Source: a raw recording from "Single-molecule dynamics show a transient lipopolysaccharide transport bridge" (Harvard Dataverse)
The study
The authors image single dye-labelled subunits (LptA, B, C, D or E) of the machine that carries LPS from the inner to the outer membrane of bacteria, inferred to be live Escherichia coli. Fast recordings are for tracking movement, slower ones for measuring how long spots last; some sets use LptC variants or LpxC inhibition.

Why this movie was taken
It is one of many lifetime recordings, collected to gather spot durations, here in untreated cells. Grey spots are labelled LptC, the inner-membrane-anchored subunit; tag and exact dye are unknown. TIRF lights only the cell side next to the coverslip. Cell outlines are not shown. The 150 frames, 0.50 s apart (0 to 74.8 s), are the start of a 200 s recording. The view is a 30.7 µm square cropped for being spot-rich, 0.080 µm per pixel after 2x enlargement. It was smoothed, background-subtracted and given fixed contrast, without bleach or drift correction. Spots can also vanish by bleaching, blinking or leaving the lit zone; some may be dye on the glass. No stimulus is recorded.

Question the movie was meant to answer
How long do individual LptC spots stay visible in one place in untreated cells?

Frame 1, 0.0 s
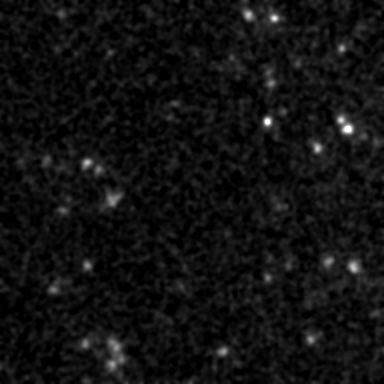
LptC is one link in the machine that moves lipopolysaccharide from the inner to the outer membrane. In *E. coli*, earlier work shows that LptB2FG uses ATP to pull LPS out of the inner membrane. LptC, tethered there by one transmembrane helix, passes it through its periplasmic domain to LptA, and LptA hands it to LptD/E in the outer membrane. When these jellyroll domains join, they form a continuous bridge across the periplasm. An LptC outside a bridge should wander in the fluid inner membrane, whereas one bridged to the much less mobile LptD/E should be held in place. How long a spot persists can therefore report how long a bridge lasts, provided dye loss is accounted for.

At the start, labelled LptC appears as roughly two dozen sparse spots in untreated cells. Several are compact, as expected of molecules held nearly still during the exposure. Fainter, smeared patches may be moving or out-of-focus LptC, and the irregular cluster and close pairs probably hold several molecules, perhaps within one cell. Brightness differs widely, so some spots may carry more than one dye or lie on the glass. A single frame cannot show binding; only persistence in place will.

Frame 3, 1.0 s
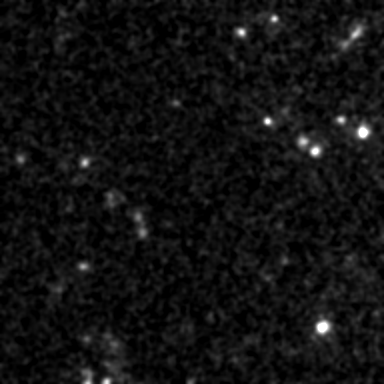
LptC already separates into molecules that stay put and molecules that roam, as expected if only some are held in bridges. At least four compact spots keep their places over three frames, to within a few tenths of a micrometre. Some are candidates for LptC tied through LptA to LptD/E, although dye on the glass would also stay still. One of them stays within 0.05 µm but lies more than 1 µm from any cell traced out by LptC, so it is probably such dye.

In one close pair, one spot stays while its brighter partner smears out at 0.5 s and is compact again about 1.2 µm away at 1.0 s. Another spot near the lower edge does much the same. If each is one molecule, LptC probably slid through the inner membrane and then slowed or was captured; a second molecule lighting up nearby could look similar. A new streak about 2 µm long suggests motion along a cell during the exposure.

Other spots vanish within 0.5 s, by moving or dye loss. One of the brightest compact spots apparently moved, so compactness in one frame shows a pause during that exposure, not lasting binding.

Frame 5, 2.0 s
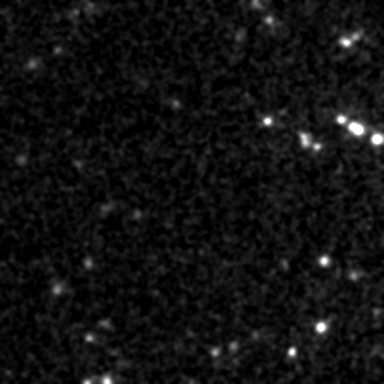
LptC keeps trading between held and mobile states. Two spots stay put across all three frames. One, in the row near the right edge, may be LptC held in a bridge; the other lies away from the cells and is probably dye on the glass. A newly lit spot, faint at 1.5 s and brighter at 2.0 s, keeps its place too, as expected if LptC has just been captured, though a molecule entering the lit zone or leaving a dark state would look alike.

The earlier streak condenses to one point, then becomes two peaks along the same axis, suggesting movement along one cell or two molecules. Several spots lie in a roughly 3 µm row, plausibly one cell's length. The row gains peaks and total signal, so it contains several LptC molecules.

A bright spot dims while another lights up about 3 µm away within 0.5 s. That is implausibly fast for a single-helix membrane protein, so these are probably different molecules. Both members of the close pair now shift by a few tenths of a micrometre, so the partner I called stationary is less firmly fixed.

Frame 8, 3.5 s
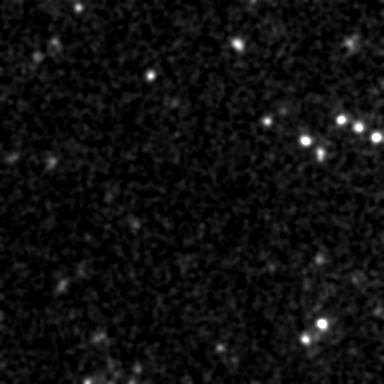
LptC in the row near the right edge now includes at least two spots that hold still. From 2.5 to 3.5 s the row's end spot stays within about 0.05 µm and its middle spot within about 0.1 µm, as expected if LptC is anchored through LptA to LptD/E. The isolated spot is just as still, but it lies away from the cells and is probably dye on the glass, so stillness alone does not prove a bridge. The row's middle spot loses its second peak by 2.5 s, leaving one compact spot, so probably one of two molecules left or went dark.

Other LptC stays restless. In the upper part of the field, two dim spots creep by a few tenths of a micrometre, then become bright and sharp at 3.5 s, suggesting that roaming molecules slowed or were captured. The close pair's brighter member settles, while its partner almost disappears, then reappears about 0.6 µm away, consistent with diffusion.

A bright lower spot shifts about 0.4 µm between 2.5 and 3.0 s, then fades sharply without moving further. Its fading in place fits bleaching, blinking or renewed motion, so this disappearance cannot by itself be read as bridge breakup.

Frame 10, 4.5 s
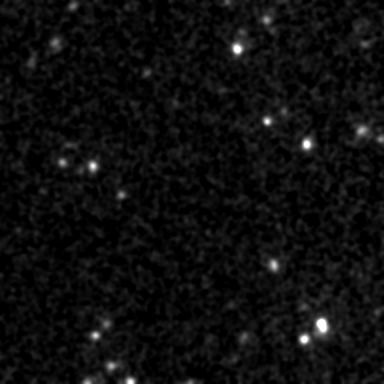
LptC's held population is turning over: some molecules stay put while others blink on or off within one or two frames. The lower-right pair keeps its places to within about 0.15 µm, consistent with LptC held in bridges. The isolated spot is equally fixed but is probably dye on the glass, since it lies away from the cells. The pair's upper member brightens and elongates at 4.5 s, so a second LptC probably arrived or lit up beside it.

The three-spot row breaks up. One end spot holds at 4.0 s, then vanishes; the middle one dims and smears, and the far one dims as it shifts about 0.3 µm. That shift suggests release or loose confinement rather than bleaching alone.

Of the two upper spots I suggested had been captured, one persists after a 0.3 µm step, but the other has already dimmed and shifted about 0.5 µm by 4.0 s, so any stop was brief. Meanwhile another LptC brightens almost in place over 1 s, a new binding candidate.

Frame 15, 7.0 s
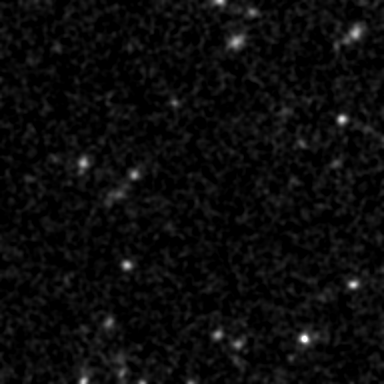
LptC signal now shows blinking as well as turnover of held molecules. Near the right edge, a streak about 2 µm long at 5.0 s gives way to two compact spots at 5.5 s. One lies within 0.05 µm of the row's end spot that went dark at 4.5 s and stays there to 7.0 s, so the same dye has probably come back on, rather than a roaming molecule docking. It sits at the very edge of the cell, so dye on the glass is possible. Its neighbour persists to 6.5 s and is gone at 7.0 s.

The lower-right pair's lower member holds its place in all six frames. The extra signal beside its partner at 4.5 s is beside this one at 5.0 s, probably a mobile LptC passing between them. The partner stays put to 6.0 s; a fainter spot lies about 0.8 µm away at 6.5 s, so release is plausible.

The isolated spot dims to under half at 6.0 s, recovers at the same point at 6.5 s and is gone in one step by 7.0 s. Away from any cell, this is probably blinking and then bleaching of dye on the glass, with no bridge involved. The same gaps in bound LptC would make bridges seem too short-lived. An upper LptC creeps about 0.5 µm and broadens, suggesting looser confinement.

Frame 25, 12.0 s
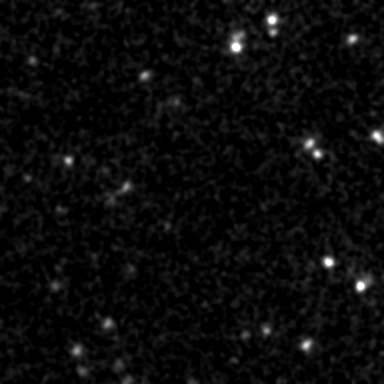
LptC's best-held molecule in a cell finally moves. The lower-right member, in place since about 3.5 s, stays within about 0.2 µm until 11.5 s, then at 12.0 s a dimmer spot lies about 0.5 µm away. Release from a bridge would do this, and movement argues against dye stuck to the glass. However, a second LptC merges with it at 9.5 s, so the later spot may be that neighbour after the original went dark.

The end spot of the row near the right edge keeps its place to 8.0 s; at 8.5 s the nearest spot is 0.8 µm away. Later spots there shift along a roughly 3 µm line, suggesting several LptC molecules roaming one cell.

New holds begin too: an upper LptC is fixed from 10.5 to 12.0 s. The spot about 1 µm away is absent at 10.5 s but otherwise marks one site from 9.5 to 12.0 s, through blinking or reoccupation. Position alone therefore cannot prove continuous binding.

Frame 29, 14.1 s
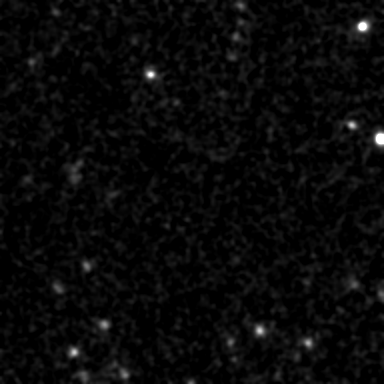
LptC ends several holds in this interval and probably starts two. Near the upper right, a spot dims, jumps about 1 µm between 12.6 and 13.1 s, then stays within about 0.3 µm while sharpening through 14.1 s. A roaming molecule captured into a bridge would do this, though a second LptC lighting up would look similar. In the upper left part of the field, an LptC is lost for two frames, returns as a dim blur at 13.6 s, and is bright and sharp at 14.1 s about 0.5 µm away, a second capture candidate, at a place another LptC lit briefly at 3.5 s.

The top LptC holds within about 0.1 µm but dims over successive frames and is gone at 14.1 s. One dye should go out in a single step, so this spot probably carried several dyes or left the lit zone gradually.

In the lower right, one LptC stays near its site, dims at 13.1 s, recovers at 13.6 s, then vanishes without a clear successor nearby, so bleaching, blinking and release all remain possible. Other spots also dim at 13.1 s, but the background stays level and one upper LptC brightens in that same frame, so these are more likely separate blinks or movements than a field-wide dip.

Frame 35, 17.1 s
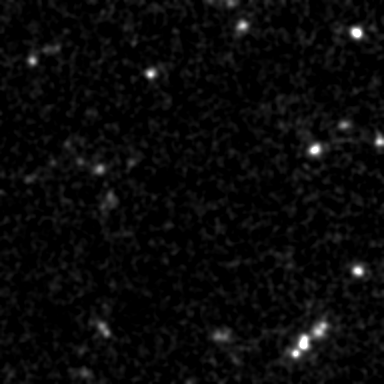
LptC now fills one probable cell with several held molecules while another group lets go. In the lower right, two spots about 1.2 µm apart resolve by 15.1 s; the end one stays within about 0.1 µm to 17.1 s, the other within about 0.4 µm. More LptC then lights up beyond them, forming a row about 3 µm long. Loose and tight holds side by side suggest some LptC is bridged and some only confined.

Nearby, a pair holds from 15.1 to 16.1 s, then both vanish; a broad dim patch at 17.1 s fits release into diffusion, though the link is uncertain. Near the right edge, a spot sharpens at 16.1 s, then moves about 0.6 µm by 17.1 s, so any capture was brief.

The upper LptC that sharpened at 14.1 s has not moved by more than about 0.05 µm and keeps its brightness, which fits one molecule in a rigid bridge. Dye on the glass could do the same, but a diffuse patch in the same place came first, which favours capture. The upper-right capture candidate disappears for two frames and returns about 0.4 µm away, which weakens my reading of stable docking.

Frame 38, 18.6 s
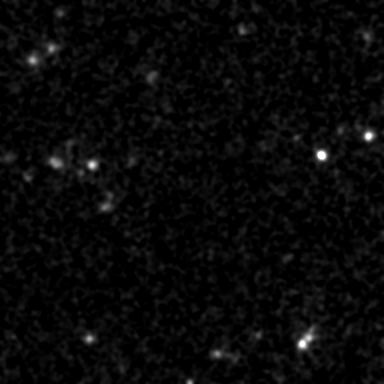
LptC ends its cleanest hold so far. The upper molecule, fixed to about 0.05 µm and equally bright since 14.1 s, is at 18.6 s only a dim, broad patch about 0.2 µm away. Diffuse LptC before and after a 4 s stop, with little other signal in that cell, is what capture into a bridge and release would look like, and it argues against dye on the glass. Bleaching of one molecule as another passed would look similar.

Near the right edge, a spot compact at 17.1 s becomes dim and broad at 17.6 s, then is compact again about 0.6 µm away, with no measurable shift between 18.1 and 18.6 s. Release and recapture would explain this, but so would one molecule leaving as another arrives. Its neighbour nearer the edge moves about 0.7 µm between 17.6 and 18.6 s, so it is not rigidly held.

An isolated lower-right LptC stays put at 17.1 and 17.6 s, then vanishes without a nearby successor, so bleaching is as plausible as release. Another upper LptC, near the top of the field, becomes dim and broad and shifts about 0.3 µm. In the lower-right row, the central LptC stays within about 0.2 µm while its outer neighbours fade, so these losses are molecule by molecule, not cell-wide.

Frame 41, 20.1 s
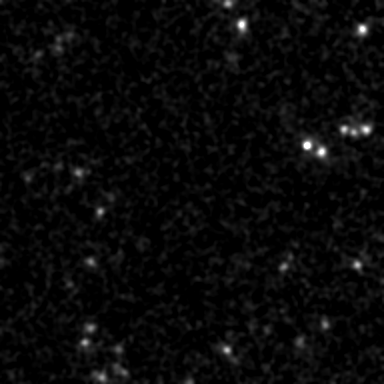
LptC may be leaving a shared site near the right edge. The spot there stays within about 0.1 µm until 19.6 s, when it dims and a broad patch appears about 1 µm away. By 20.1 s that patch is compact and bright, and the original spot has shifted about 0.25 µm. Two LptC molecules may have overlapped, with one roaming off and slowing or being recaptured. Independent blinking and arrival would also fit, and the shift makes a single rigid hold less likely. Next to it, LptC resolves into a three-spot row about 2 µm long, probably several molecules in one cell.

The upper LptC that seemed mobile at 18.6 s stays within about 0.1 µm from 19.1 to 20.1 s while brightening, so it was perhaps only briefly unbound or out of focus. In the lower right, the central LptC loses most of its brightness after 19.1 s but moves only about 0.3 µm, so its loss need not mean bridge breakup. The upper-left pair weakens to diffuse patches, consistent with dye loss or renewed diffusion.

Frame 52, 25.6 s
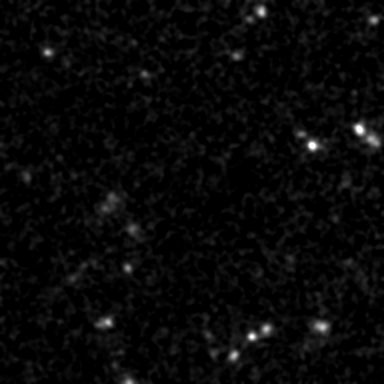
LptC sites near the right edge are reused, so a spot's disappearance need not end a site's occupancy. One member of the pair seen at 20.1 s holds within about 0.1 µm to 22.1 s, while the other is gone by 21.1 s, so any recapture there was brief. By 23.6 s several LptC molecules form a row there; at 24.6 s all are absent, then a bright spot returns within about 0.1 µm of the row's end. The adjacent group is bright at 24.6 s, which argues against a field-wide dip; blinking, a local focus change or reoccupation remain possible. Lower down, another LptC site alternates between compact (21.1 and 24.6 s) and broad or dark, suggesting loose confinement or repeated visits.

In the upper left, a streak about 1.5 µm long condenses by 24.6 s into a spot that holds within about 0.2 µm to 25.6 s, a good capture candidate. The top LptC instead broadens at 22.1 s, and by 23.1 s only dimmer spots lie over 1 µm away, consistent with release.

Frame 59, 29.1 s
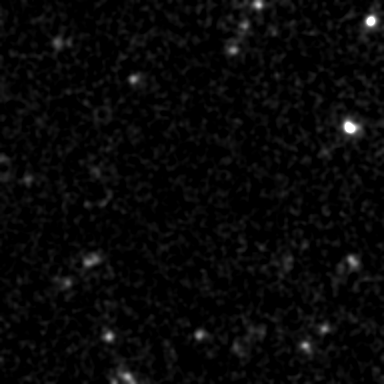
LptC gathers at the site near the right edge. The pair there dims at 26.1 s, then a brighter spot appears at 26.6 s and seems to trade places with one about 1.5 µm away at 27.1 s. By 28.1 s a very bright spot has formed, and at 28.6 s it shows two peaks well over 0.5 µm apart, so it probably holds several LptC molecules. Its signal wanders by several tenths of a micrometre to 29.1 s, too loose and crowded to read as one bridge.

The clearest single-molecule candidate lies in the upper part of the field, in a cell otherwise almost dark. LptC keeps its place to 26.6 s, smears across the space between the two sites at 27.1 and 27.6 s, then holds again about 1 µm away from 28.1 to 29.1 s, consistent with release, diffusion and recapture. The second spot is somewhat brighter, so a different molecule cannot be excluded.

The upper-left capture candidate is gone by 26.1 s, so that hold lasted only about a second. The lower-right row breaks up by 27.1 s, while a neighbouring site lights again at 28.1 s within about 0.2 µm after about 2 s dark, through blinking or reoccupation.

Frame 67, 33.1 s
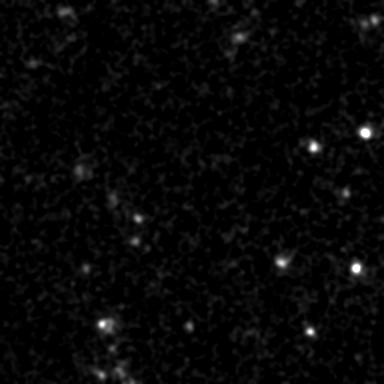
LptC's clearest hold this time is in the lower right: a broad spot at 31.1 s sharpens and brightens by 31.6 s, then stays within about 0.2 µm to 33.1 s, as if a mobile molecule had been captured into a bridge, though arrival of a second dye would also brighten it. Nearly all LptC signal nearer the right edge is lost at 31.6 s while this spot is bright, so no field-wide dip explains that loss.

The crowded right-edge site resolves into two spots about 1 µm apart at 29.6 s, supporting several LptC molecules there. Both are absent at 30.6 s. One returns within about 0.2 µm at 31.1 s beside a diffuse patch, and by 32.6 s a new hold begins nearby. Below it, a LptC site is dark at 31.1 and 31.6 s, then relights within about 0.4 µm; blinking or reoccupation fits.

On the left, LptC holds from 30.6 to 31.6 s and is gone by 32.6 s. The top-right LptC shifts by up to 1 µm, suggesting loose confinement.

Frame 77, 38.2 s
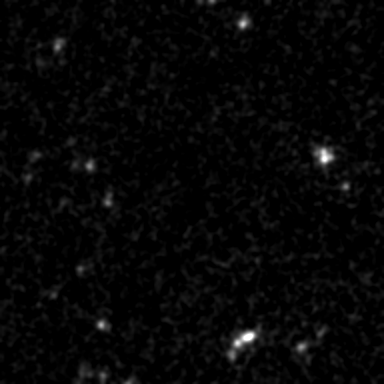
LptC keeps one bright group by the right edge for about 3 s but does not hold it in place. Its signal shifts back and forth over about 1 µm between 34.6 and 37.1 s, once by a full micrometre within half a second, and is gone by 38.2 s. Several LptC molecules roaming one cell, or lighting up in turn, fit this better than one fixed bridge. A neighbour about 3 µm away becomes broad, lumpy and brighter as it goes. That is far for LptC to diffuse in a second, so these are probably different molecules.

Just below, LptC holds within about 0.1 µm from 34.6 to 36.1 s, nearly vanishes at 36.6 s, then returns to the same place at 37.1 s, through blinking or reoccupation. The capture candidate from 33.1 s dims in place and is gone by 34.1 s with no visible shift, so dye loss explains its end as well as release does.

At the bottom, a diffuse patch at 36.6 s gives way to compact spots. The brightest site is lit at 37.1 and 38.2 s within about 0.3 µm but is blurred between, so capture in this crowded cluster is uncertain.

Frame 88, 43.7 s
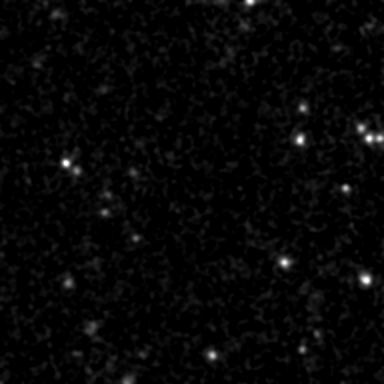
LptC shows one of its longest occupied sites so far near the right edge, but two molecules probably share it. A faint spot at 38.2 s is bright and compact by 39.2 s and stays within about 0.1 µm from 39.7 to 41.7 s. At 42.2 s it falls to less than half its brightness and its centre shifts about 0.2 µm; the dimmer spot then stays within about 0.05 µm to 43.7 s. Two LptC molecules side by side, one of which left or went dark, would do this. The one that remains is a good candidate for LptC bridged to LptD/E, though dye stuck to the glass could also fit.

The lumpy group above it resolves into two spots that end up nearly 2 µm apart and are gone by 41.2 s, supporting several mobile LptC molecules. Close to the edge, one LptC holds within about 0.3 µm from 41.2 s while neighbours come and go. Lower down, another site is dark at 40.2 s and nearly dark at 42.7 s, yet relights within about 0.5 µm, through blinking or reoccupation.

The bottom capture candidate from 38.2 s has faded to a dim patch by 39.2 s, so any capture was brief.

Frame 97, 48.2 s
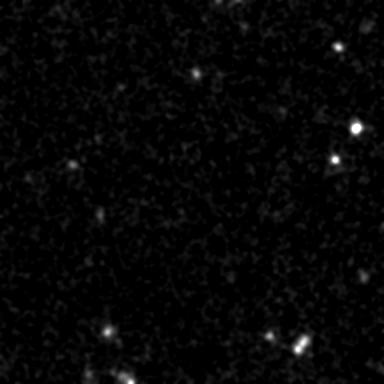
LptC appears to let go of one hold near the right edge, then slow again. Below the crowded row, the dim spot left at the long-held site stays within about 0.1 µm to 45.7 s. By 46.2 s a brighter, elongated spot lies about 1 µm away, then only a diffuse streak at 46.7 s. From 47.2 to 48.2 s a compact spot stays within about 0.3 µm, some 2.4 µm from the first site. Release, diffusion and recapture would fit, and movement would argue against glass-stuck dye. A second LptC lies near the final site at 46.2 s; a dim neighbour is still there at 47.7 s, beside the settled spot, which favours the traveller as the one that settled. But the settled spot is more than half again as bright as the one that left, so its identity stays uncertain.

The row itself shrinks from three spots to one faint spot by 47.2 s. That spot brightens several-fold by 48.2 s, so another LptC probably joined it.

Higher up, an LptC sharpens at 46.7 s and stays within about 0.3 µm, a new capture candidate at a site briefly lit at 44.2 s. The bright lower-right spot vanishes after 45.2 s and is faint at its site at 48.2 s, through blinking or reoccupation.

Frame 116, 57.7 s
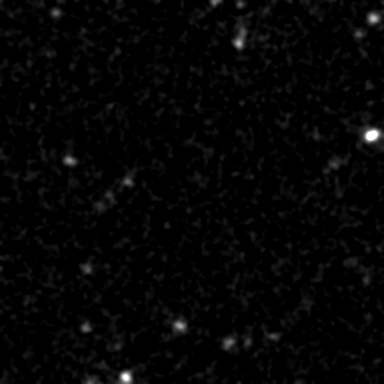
LptC walks along one cell in the upper-right corner. Two molecules are lit there together from 50.7 to 52.2 s, about 2 µm apart at the end. Once one goes dark, the other shifts step by step about 2 µm along the cell between 53.2 and 55.7 s, as LptC diffusing in the inner membrane without a lasting stop would, although another molecule may join the track.

Elsewhere LptC keeps returning to the same places. In the group near the right edge, one site lights at 49.7 s, shows two peaks at 51.2 s and is still very bright at 53.2 s, all within about 0.3 µm, so it probably gathered at least two molecules. It is dark at 54.7 s, and a dimmer spot lies about 0.5 µm away at 56.2 s. The compact spot just below, which I suggested had settled by 48.2 s, fades in place by 49.7 s, is absent at 53.2 s and is back at its site at 56.2 s. Blinking or reoccupation fits both.

In the lower right, one LptC keeps within about 0.3 µm from 51.2 to 54.7 s with fluctuating brightness, a possible bridge, and is dark at 56.2 s while right-edge spots stay bright, so the loss is local.

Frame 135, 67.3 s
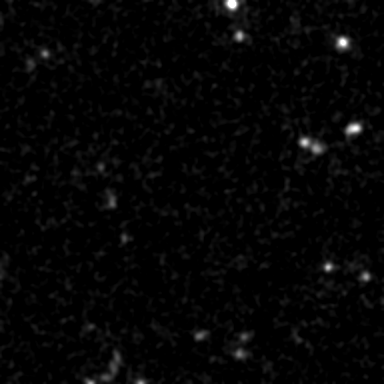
LptC's clearest hold here is in the lower right: one compact spot stays within about 0.1 µm from 63.8 to 67.3 s at steady brightness, as expected if bridged to LptD/E. About 3 µm away, another site is bright from 64.8 to 66.3 s, dark at 66.8 s and lit again at 67.3 s, all within about 0.3 µm, through blinking or reoccupation. Dye on the glass could also fit.

Nearer the right edge, LptC seems to share one cell among several stopping places. At 62.2 s spots fall along a line about 4 µm long. The middle site, then faint, brightens at 62.8 s, but its LptC roams over about 1 µm and smears at 64.8 s before staying within about 0.2 µm from 65.3 to 66.3 s, so any capture lasted only about a second. The end site is lit at 59.2, 62.2 and 67.3 s but dark between, through blinking or reoccupation. The very bright edge spot wanders by up to about 1 µm before signal appears about 2 µm away at 67.3 s, arguing against one rigid bridge.

Roughly sixteen spots remain after a minute, against two dozen at the start, and the light from the cells above background has fallen by about a quarter. Bleaching is therefore thinning the labelled LptC without emptying the visible pool.

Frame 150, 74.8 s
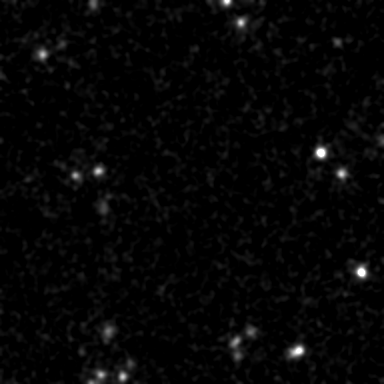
LptC ends the lower-right hold within half a second: both spots there at 67.3 s are only dim, broad patches at 67.8 s and gone by 68.3 s, while spots elsewhere stay bright, so the loss is local. One site relights within about 0.5 µm at 69.3 to 69.8 s, the other within about 0.5 µm at 74.8 s. Blinking or reoccupation fits, so gaps still blur bridge lifetime.

Near the right edge, LptC keeps using one cell about 4 µm long. From 72.3 to 74.8 s one stopping place is lit in every frame, wandering within about 0.5 µm and more than doubling in brightness by 73.8 s. That suggests several LptC molecules in loose confinement rather than one bridge; a second spot about 2 µm away is lit by 74.3 s. The bright LptC closest to the edge shifts by up to about 0.7 µm between 68.8 and 72.3 s and then flickers, so it is not rigidly held either.

The bright upper-right spot drops sharply by 68.3 s, but dimmer LptC recurs near its site, perhaps after one of several dyes went dark.

Across the movie, most stationary LptC spots last about a second or less and only a few last several seconds; dye loss and crowding prevent reading these directly as bridge lifetimes.

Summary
In earlier work on *E. coli*, LptB2FG uses ATP to extract lipopolysaccharide from the inner membrane and passes it through LptC and LptA to LptD/E in the outer membrane [PMC8727689]. Inner-membrane proteins usually diffuse freely but take on the restricted mobility of outer-membrane proteins when bridged to them, as shown for TolA [PMC5852019]. LptC should therefore be held when its bridge is assembled and roam when it is not. The movie fits that picture without proving it. From the first seconds, some LptC spots kept their place while others smeared or shifted by about a micrometre. The cleanest case is an upper LptC: a blur at 13.6 s, a spot fixed to about 0.05 µm from 14.1 to 18.1 s, then a blur again at 18.6 s. One lower-right LptC stayed within about 0.2 µm from 3.5 to 11.5 s. From about 24.6 to 29.1 s another upper LptC seemed to stop, move about 1 µm and stop again, and near the upper right one walked about 2 µm along its cell (53.2–55.7 s). The visible pool thinned: about two dozen spots at the start became roughly sixteen, and cell light above background fell by about 40% by the end, as bleaching would cause.

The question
The movie answers this partly. Counting every stationary spot (within 0.2 µm) that both appeared and vanished during the movie gives 844 visits. Of these, 43% lasted at least two frames (about 1 s), 17% at least three and 5% at least five (2.5 s). Beyond three frames, about half of the remaining visits ended every 0.5 s. The longest lasted 17 frames (about 8.5 s); the next-cleanest, at 14.1–18.1 s, lasted nine. Single-frame visits include moving molecules and noise, and spots dropping briefly below threshold are cut short. These are visible durations, not bridge lifetimes. The steadiest spot (0–6.5 s) lay away from the cells and is probably dye on the glass. In a companion LptC recording with cells outlined, about two thirds of holds of ten frames or more lay off the cells, against about a tenth of single-frame spots, so long holds need a cell outline before they count. The site held from 39.2 to about 45.7 s was probably two molecules in succession. With the same counting, a companion LptA recording held far longer (30% of visits reached five frames), but it differs in subunit and perhaps in dye and illumination. A true lifetime needs tracking over the full 200 s, cell outlines and bleaching correction.

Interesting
1. LptC sites relit after dark gaps (24.6–25.1 s, 28.1 s, 37.1 s). Blinking could explain this, or LptD/E could mark lasting docking sites. The probable glass-bound spot dimmed by more than half and recovered (6.0–6.5 s), so brief dye blinking alone can make such gaps. Imaging LptD in a second colour, and measuring gaps in fixed cells at several laser powers, would help.

2. LptC apparently went from mobile to held and back to mobile (13.6–18.6 s), and elsewhere stopped, moved and stopped again (24.6–29.1 s), perhaps by joining and leaving bridges. My confidence is moderate for the first and lower for the second, whose later spot was brighter, because a second molecule could have lit up. Sparser labelling, faster tracking and an LptC variant that cannot bind LptA would test it; stops should become rarer.

3. Some sites became very bright, split into two peaks or lost half their light with a small shift (28.6, 42.2, 51.2 s). Several LptC molecules probably met there, by chance or at transport-rich patches. That several were present is fairly likely; organised clustering is speculative. Counting bleaching steps and comparing cluster frequency with random placement inside outlined cells would test it.

